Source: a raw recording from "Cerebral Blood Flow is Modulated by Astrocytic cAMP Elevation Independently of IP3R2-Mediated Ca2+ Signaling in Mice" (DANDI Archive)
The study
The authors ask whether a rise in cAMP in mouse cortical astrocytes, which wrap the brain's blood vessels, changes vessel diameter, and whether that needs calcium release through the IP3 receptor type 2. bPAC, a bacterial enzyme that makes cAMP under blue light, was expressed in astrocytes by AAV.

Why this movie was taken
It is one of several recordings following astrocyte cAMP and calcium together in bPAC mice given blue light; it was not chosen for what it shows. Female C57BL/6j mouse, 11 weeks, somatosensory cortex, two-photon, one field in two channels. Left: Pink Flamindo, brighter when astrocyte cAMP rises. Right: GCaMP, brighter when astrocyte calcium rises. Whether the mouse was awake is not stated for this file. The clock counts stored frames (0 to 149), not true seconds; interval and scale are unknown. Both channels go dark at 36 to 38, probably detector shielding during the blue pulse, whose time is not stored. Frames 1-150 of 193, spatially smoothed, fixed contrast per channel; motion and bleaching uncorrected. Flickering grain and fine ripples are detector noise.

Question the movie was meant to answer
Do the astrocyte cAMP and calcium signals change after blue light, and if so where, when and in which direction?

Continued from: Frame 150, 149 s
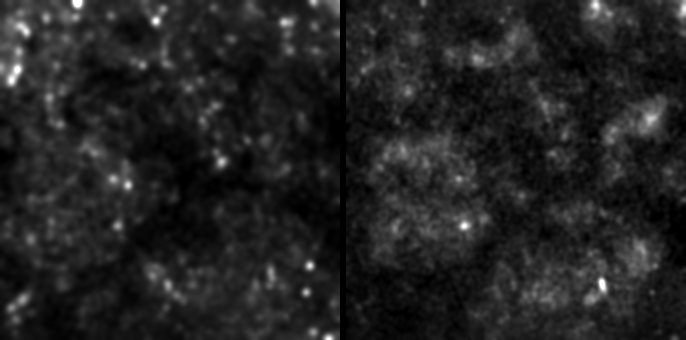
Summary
Astrocytes fill separate territories with bushy processes. They make cAMP through adenylyl cyclases, here supplemented by bPAC, and phosphodiesterases break it down. Their calcium comes largely from stores opened through IP3 receptor type 2, and pumps clear it.

Both signals stayed near baseline until about 31 s, when GCaMP began a weak rise in the left and lower right arbors. It peaked at 34 s, about a quarter above rest in the upper left arbor, and had largely subsided there by 35 s. The detectors went dark at 36 to 38 s, probably during the blue pulse. From 39 to 42 s calcium climbed again in the left arbor and in a lower right patch, which peaked first, as the tissue shifted briefly in depth. A strong burst followed at 43 s. At 44 s nearly half the field was well above rest, including the left arbor at more than three times baseline, the top, the central border and the compact patch on the right. At 45 s the left arbor was clearing while the border and upper right corner held. Most sites had faded by 46 s and were near rest by about 48 s.

No further burst came by 149 s. From about 68 s both sensors dimmed together over the upper field, which reflects shading or depth, not signalling.

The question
The movie answers this partly. Calcium rose strongly after the presumed blue pulse, at 43 to 45 s, about five stored frames after the gap, across most territories. Compare 38, 44 and 71 s.

Pink Flamindo also rose at 43 to 45 s, by about a quarter to a half where calcium rose most, and was back to baseline by 47 s. It matched calcium in place and time at a fixed ratio, so bleed-through of GCaMP light is the simplest reading, although a small real cAMP rise could lie beneath it. No lasting cAMP rise followed. In another recording of the same field, Pink Flamindo stayed about 8% up after calcium had fallen, so a change of that size would have been seen here.

bPAC is not shown to be the cause. Calcium was active before the gap, the depth shift at 42 s suggests movement, and in a control mouse without bPAC, filmed awake with a one-photon macroscope, astrocyte calcium also rose within seconds of a blue pulse. In other work startle raised astrocyte calcium without a detectable Pink Flamindo rise (PMC6981284). Nothing here tests IP3 receptor type 2.

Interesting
1. Distant sites rose within about two frames, with dimmer tissue between them: the lower right patch peaked at 42 s, most sites, including the left arbor, at 44 s, and the upper right corner held to 45 s. This could mean a shared drive, such as bPAC or noradrenaline, rather than one spreading wave. I am moderately confident of the staggered order, but unsure of its cause. Faster imaging, light-only controls and adrenergic blockers would test it.

2. Active spots lined the central dark region at 44 to 45 s, after the left arbor. If that region is a vessel, endfeet may have joined the burst, placing calcium where it could affect vessel tone. Confidence is low. A dye in the plasma, with diameter measured alongside calcium, would test it.

3. The elongated lower right spot shines throughout and did not rise with the burst, unlike the left edge spot, which did. It could be dense label, or a compartment with high resting calcium, and clipping may hide a rise. I am fairly sure it persists, but not of what it is. Co-expressing a calcium-insensitive fluorescent protein, or imaging GCaMP lifetime after correcting for motion, would separate these possibilities.

